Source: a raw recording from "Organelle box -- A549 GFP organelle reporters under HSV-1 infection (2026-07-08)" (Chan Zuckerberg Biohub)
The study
Live A549 human lung adenocarcinoma cells, each well carrying one GFP-tagged organelle marker, are filmed uninfected or with mCherry-tagged herpes simplex virus 1 (HSV-1) added at MOI 3, on a spinning-disk confocal.

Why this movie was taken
It is one of 32 infected fields (wells B1, C1) with this marker, collected alongside 18 uninfected control fields (wells A1, D1) to follow organelles during infection; it was not chosen for what it shows. Four panels of one field: top left, GFP-SEC61B (endoplasmic reticulum), a maximum projection that may not span the cells' whole depth; top right, label-free phase reconstructed from brightfield, one plane; bottom left, the virus's mCherry, which fills infected cells, one plane; bottom right, Hoechst (DNA), one plane. Only 7 frames, at 0, 3, 6, 9, 12, 15 and 18 h after virus was added; 0.351 µm per pixel. Cells can move, divide or detach unseen between frames. Fluorescence is reduced in size, with fixed contrast and gamma 0.7; the brightest parts can saturate. Bleaching, drift and focus are uncorrected.

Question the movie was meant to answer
Do the ER reporter, cell shape, nuclear DNA stain and viral mCherry signal change over 18 h after HSV-1 is added, and if so, when and in which cells?

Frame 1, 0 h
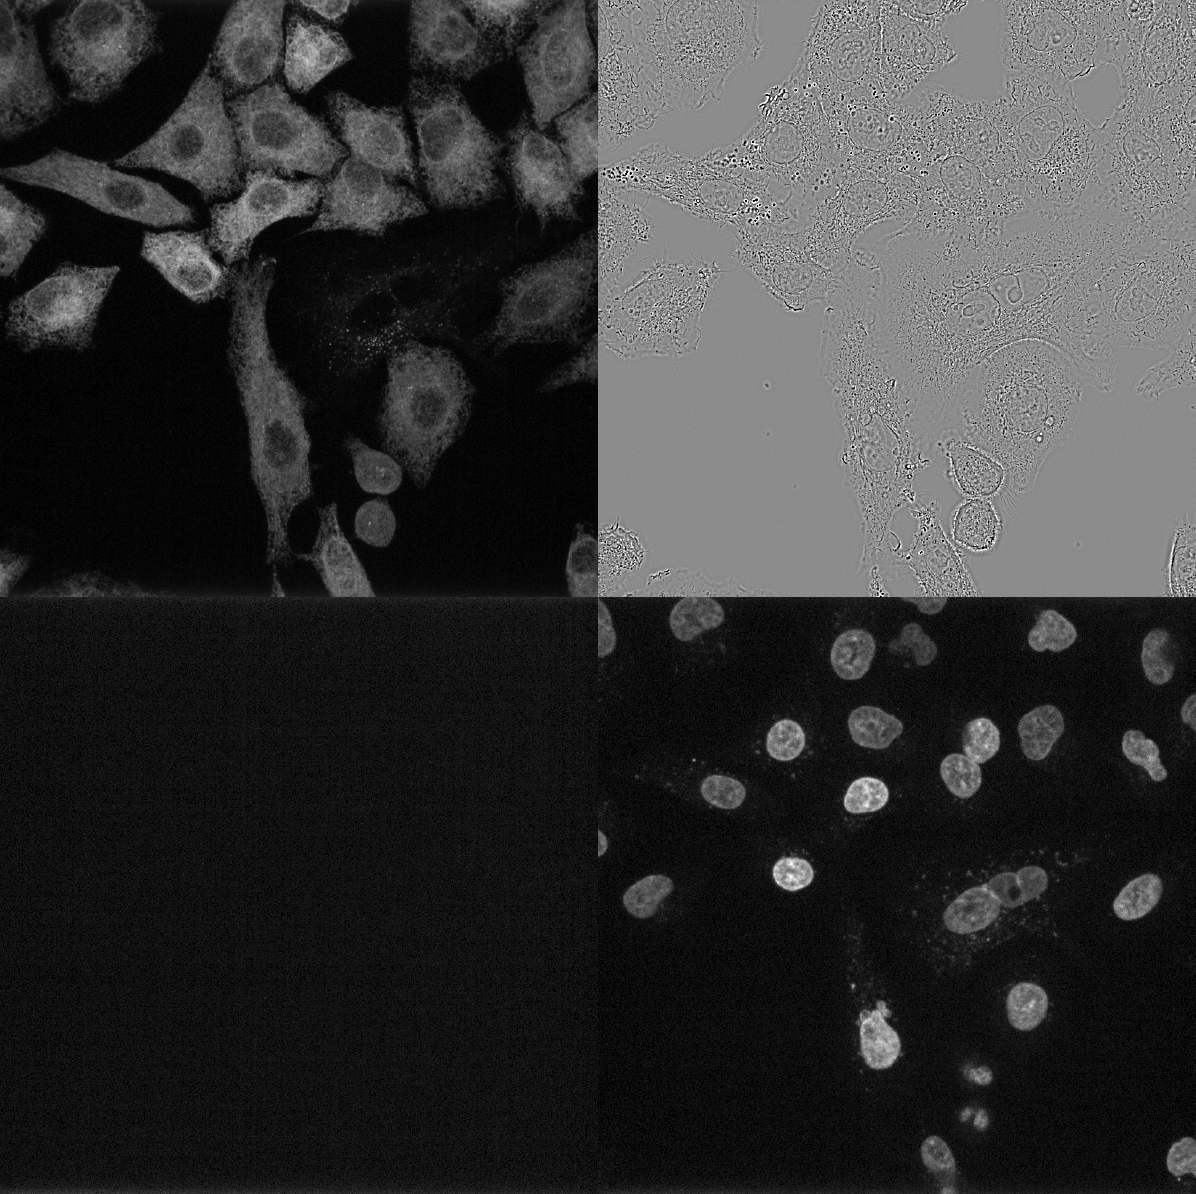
These A549 lung adenocarcinoma cells carry GFP on SEC61B, a tail-anchored subunit of the translocon through which nascent proteins enter the ER. The marker therefore reports ER membrane, including the nuclear envelope continuous with it. HSV-1 is known to deliver its genome to the nucleus, express genes in an immediate-early, early and late cascade, make its glycoproteins at the ER, and send new capsids out through the nuclear membranes. The experiment asks whether ER, cell shape and DNA change as that program runs. At MOI 3, about 95% of cells should receive at least one infectious unit if the titre holds in A549.

No cell yet shows viral mCherry, as expected before viral genes are expressed; this cannot tell us which cells have taken up virus. Most cells are flat and well spread, with ER filling the cytoplasm around darker nuclei, and Hoechst shows textured, mostly smooth-edged nuclei. The population is already uneven: SEC61B level varies between neighbours, and one very broad cell with several clustered nuclei has only faint, punctate signal. Two adjoining round cells contain small, compact DNA masses; they may be fresh daughters or dying cells, but their rounding precedes any plausible viral effect.

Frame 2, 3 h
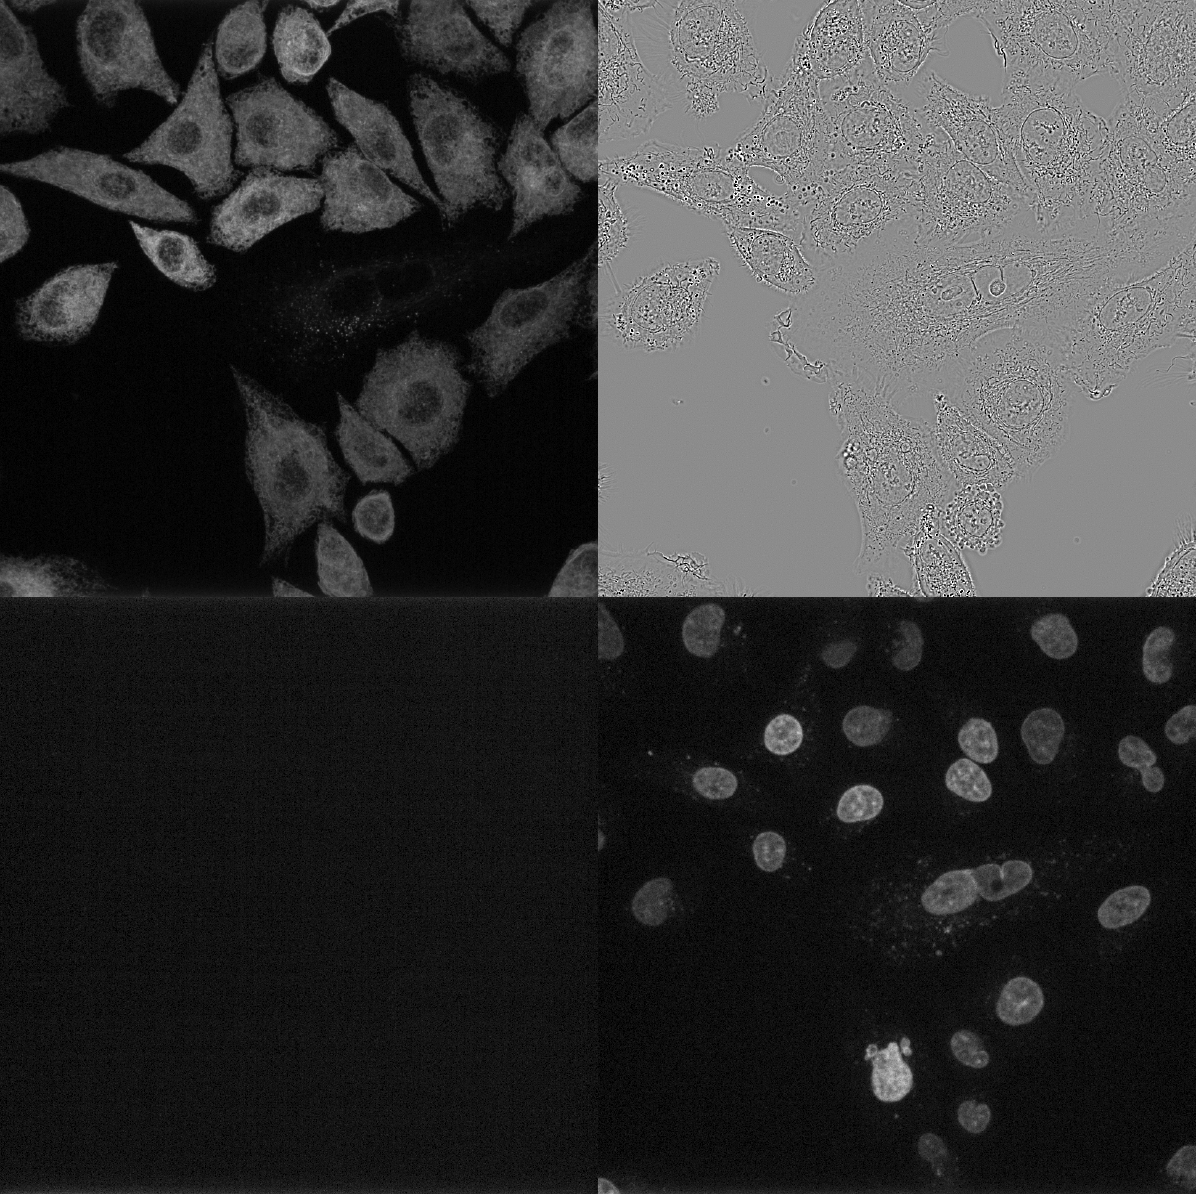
The cells are still attached, migrating and finishing division, and viral mCherry remains undetectable, but the population has stopped spreading. SEC61B-marked cells cover about the same area as at 0 h, whereas uninfected fields filmed alongside gained 13-28% over these 3 h; several top cells have narrowed, opening gaps. In other cells HSV-1 immediate-early transcription usually starts within the first hours, so an early effect of virus is possible, with reporter protein too scarce or too immature to see. SEC61B still marks a continuous ER around mostly smooth-edged nuclei, with no consistent change across the field.

The two round cells were most likely fresh daughters, not dying cells: their compact DNA has expanded into larger interphase-like nuclei. One has flattened into a small wedge, while the other remains round. Nearby, the long cell has shortened and broadened while keeping its strongly stained, blebbed nucleus, a defect that was there when virus was added. The multinucleate, SEC61B-poor cell has extended its thin margin into space the long cell vacated. Nuclei look dimmer with Hoechst, but uninfected nuclei dim too, so bleaching or dye loss is the likelier cause.

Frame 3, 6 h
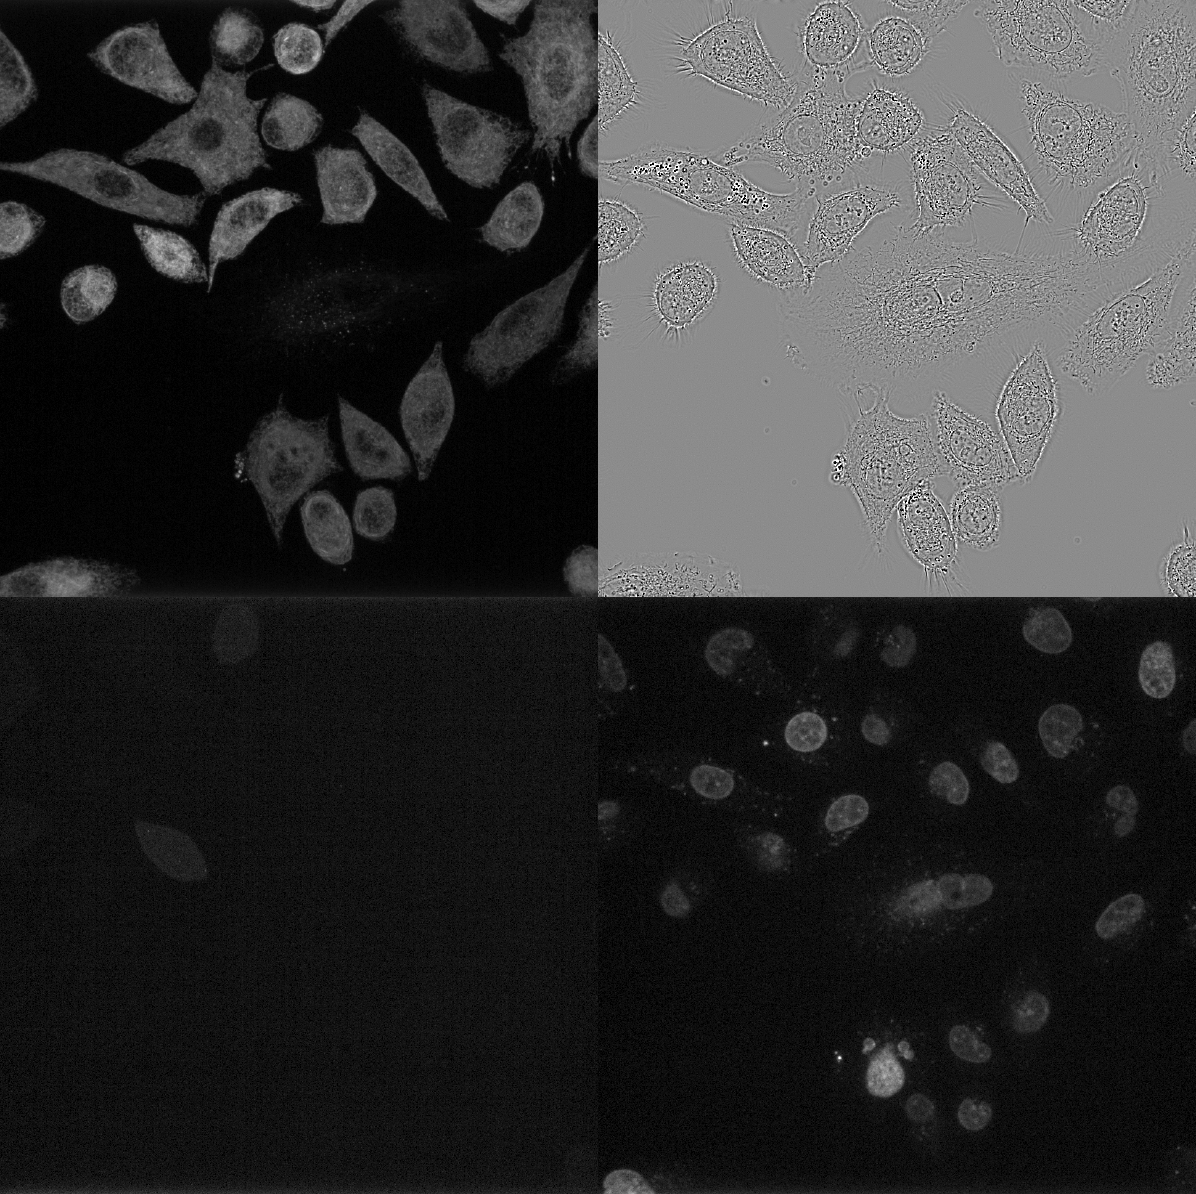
Infection is now visible: viral mCherry fills the small, SEC61B-rich spindle cell and a rounded cell near the top, with only traces in a few cells at the field's edges. Viral gene expression therefore crossed detection between 3 and 6 h in these cells. The others may be uninfected, or infected with too little mature reporter to see.

Cell shape is changing more widely than mCherry. Many flat cells have contracted into spindles or rounded up, opening gaps between neighbours and leaving spiky processes, probably retraction fibres still anchored to the substrate. SEC61B-marked cells cover about a quarter less area than at 0 h, while in uninfected fields imaged the same way they cover 24-50% more. Imaging stress alone therefore does not explain the contraction, and early HSV-1 cytopathic effect, in which adhesion and cytoskeleton are remodelled, fits better. Most contracted cells still lack mCherry, so either shape responds before the reporter is visible or exposure to virus is enough. The multinucleate cell remains broadly spread.

SEC61B looks denser and covers nuclei more in contracted cells, as expected when the same ER is projected through a thicker cell, so this is not evidence of ER expansion. Several Hoechst-stained nuclei, including the spindle cell's, have blurred, probably by leaving the focal plane.

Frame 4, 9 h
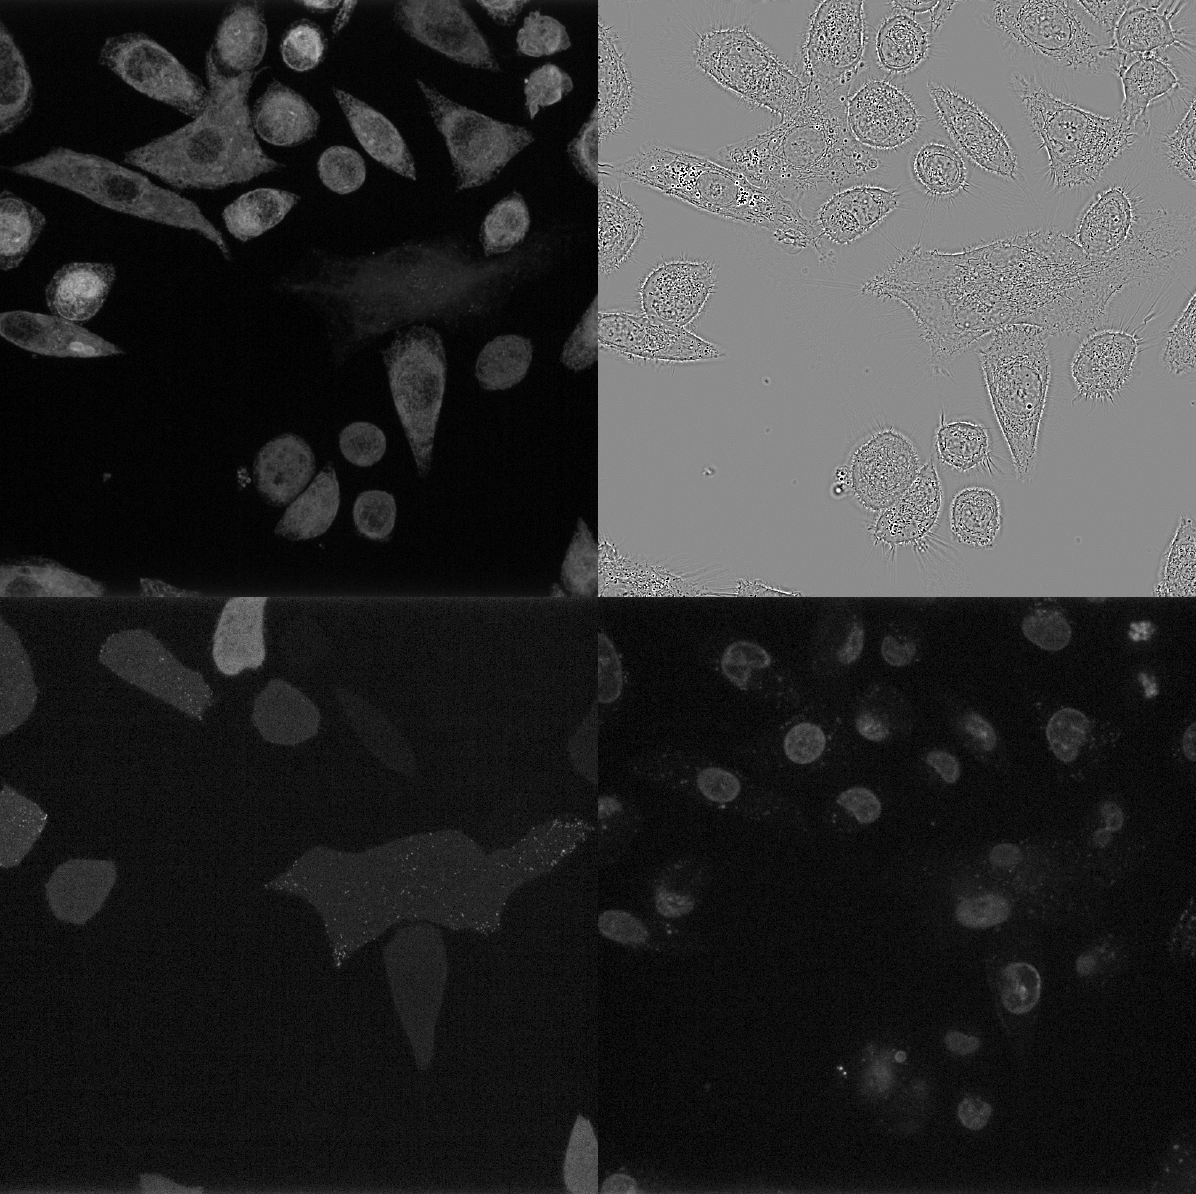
Viral gene expression is becoming detectable in many more cells, with staggered timing. Virus mCherry has brightened strongly in the rounded cell near the top and now fills about a dozen others faintly to moderately, including the multinucleate cell. Viral dose, entry time and host-cell state could all set this stagger; even at MOI 5, reporter onset varied by more than 3 h among Vero cells (PMC5671993). The small spindle cell that led at 6 h can no longer be identified; it may have moved or detached.

The multinucleate cell has retracted into concave edges between anchored corners, as mCherry appears. Its SEC61B signal has at least doubled since 6 h and now fills a continuous cytoplasm instead of scattered puncta; thickening on retraction could contribute. In the lower group, the formerly long cell with the blebbed nucleus and the once wedge-shaped daughter have rounded without mCherry. Their larger neighbour, now a tapered wedge touching the multinucleate cell, has mCherry and stays spread, so rounding does not track reporter level.

This large wedge cell's Hoechst looks rim-enriched around a bright internal mass, which could be chromatin displaced by viral replication compartments, but such nuclei are not yet commoner than in uninfected fields. Two small mCherry-negative cells with clumped DNA, where one broad cell lay, are probably new daughters, though apoptosis is possible.

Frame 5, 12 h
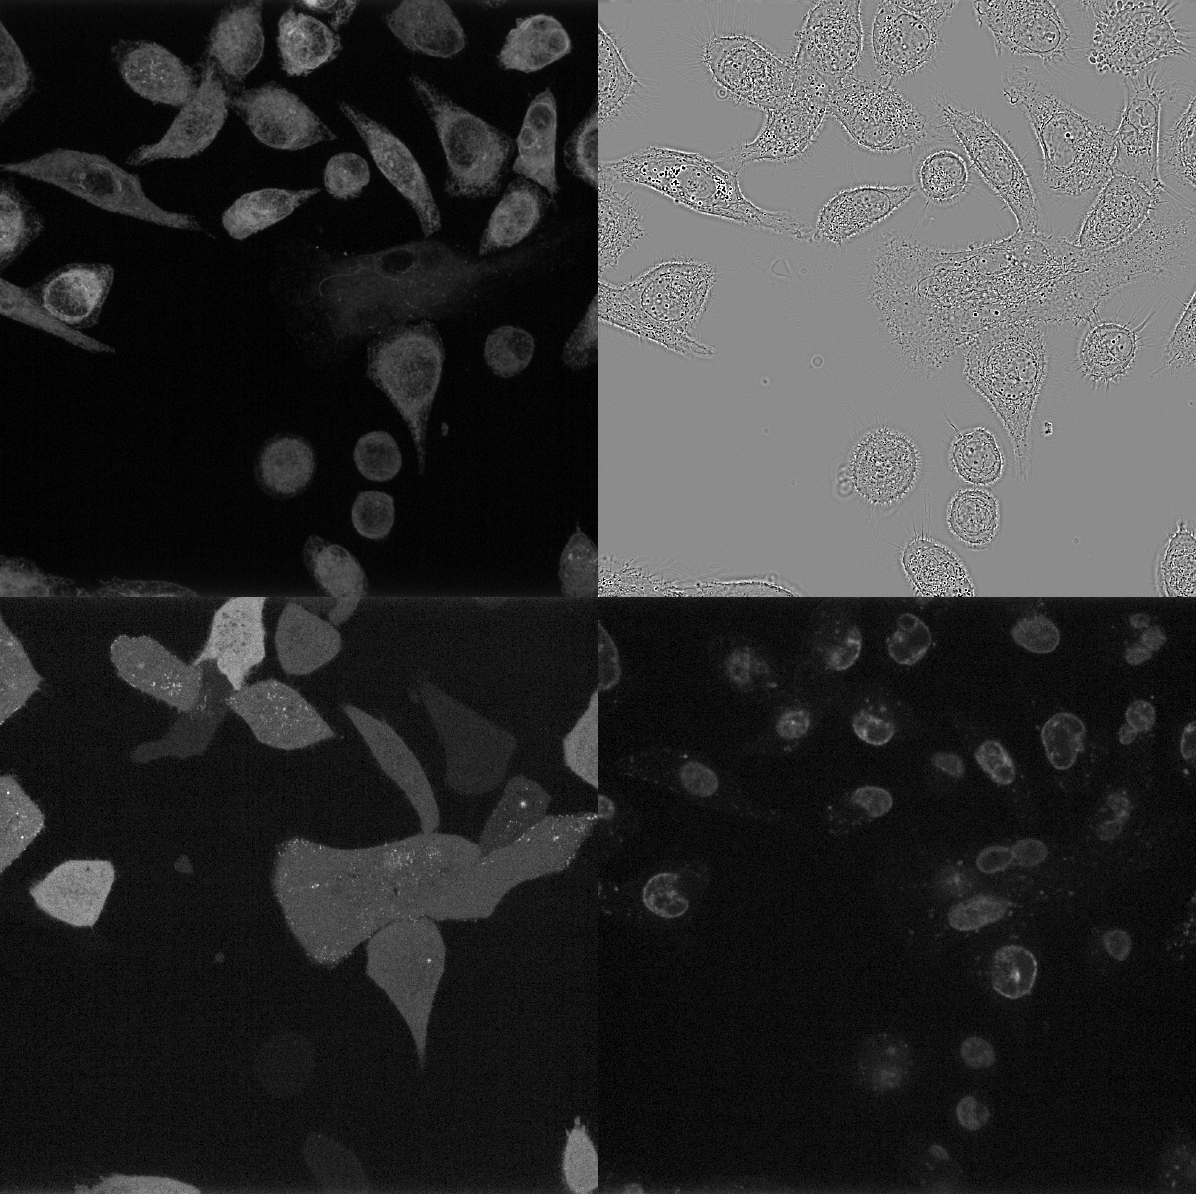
Viral gene expression is spreading and intensifying. Virus mCherry rises in most cells already positive, steeply in the compact cell near the left edge, and becomes detectable in about six more. One is the large round cell of the lower group, formerly the long cell with the blebbed nucleus, so undetected infection now looks plausible for its earlier rounding. Its two smaller round neighbours, the daughters present at 0 h, stay negative, as does the slender bipolar cell in the upper left.

Cell shape is not moving one way. The multinucleate cell has pushed one retracted edge back out and keeps its raised SEC61B, and two rounded cells near the top have respread, all while gaining mCherry. The broad flat cell among them has instead shrunk to a narrow crescent.

Rim-enriched Hoechst now marks about a third of measured nuclei here, against fewer than one in ten in uninfected fields, and is clear in several mCherry-positive cells including the large wedge cell; the mCherry-negative bipolar cell stays evenly stained. This strengthens the case for chromatin displaced by viral replication, as described in other cells (PMC6832731), though focus could contribute. The clumped pair were daughters: they have spread and rebuilt interphase, if lobed, nuclei. SEC61B still shows no shared rearrangement.

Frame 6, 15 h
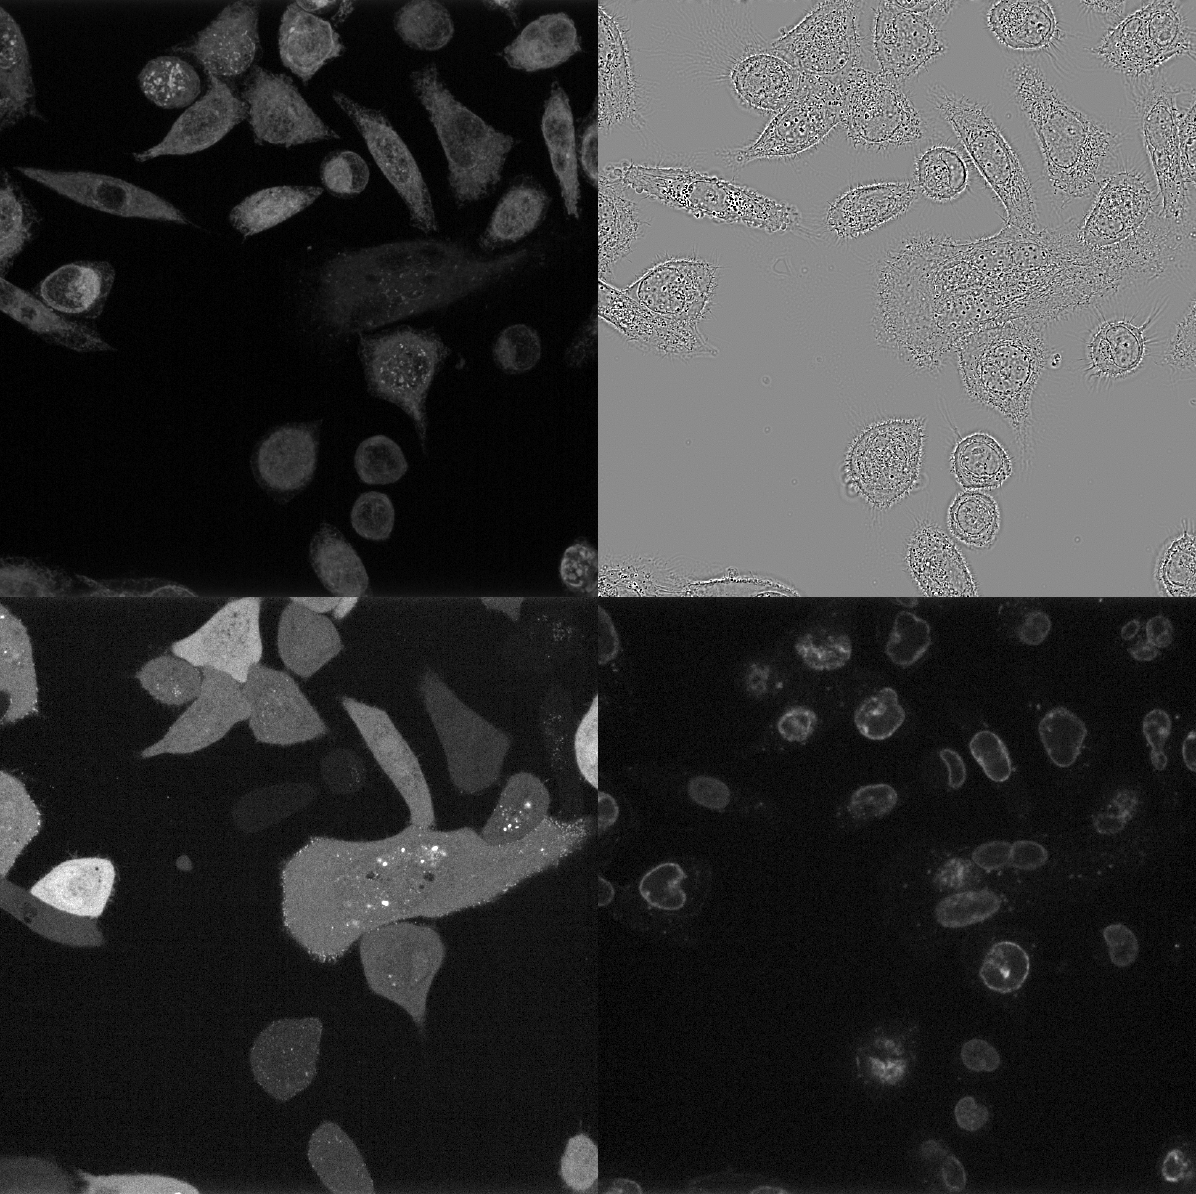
A shared SEC61B change is now emerging, so ER or nuclear membrane appears to be remodelled late in infection. Discrete bright foci have formed over the large wedge cell's nucleus, in a newly rounded cell in the top cluster and in the cell at the lower right corner, with finer points in the bright top cell; all are mCherry-positive. The brightest infected cell instead keeps the dense SEC61B patch beside its nucleus that it has had since it rounded up, while the mCherry-negative bipolar cell shows no foci. Folded nuclear membrane or collapsed, clustered ER could produce the foci; a projection cannot separate these.

Viral expression keeps recruiting late starters: mCherry appears in the spindle beside the brightest cell, faintly in two central neighbours and in the upper-right pair of daughters, and rises steeply in the crescent cell. The two small round cells remain negative. Rim-enriched Hoechst now marks about half of measured nuclei. Large mCherry puncta in the multinucleate cell and its neighbour are probably lysosomes retaining the acid-stable protein.

The large round cell of the lower group has partly respread as mCherry rises, so rounding is not a one-way stage of infection here.

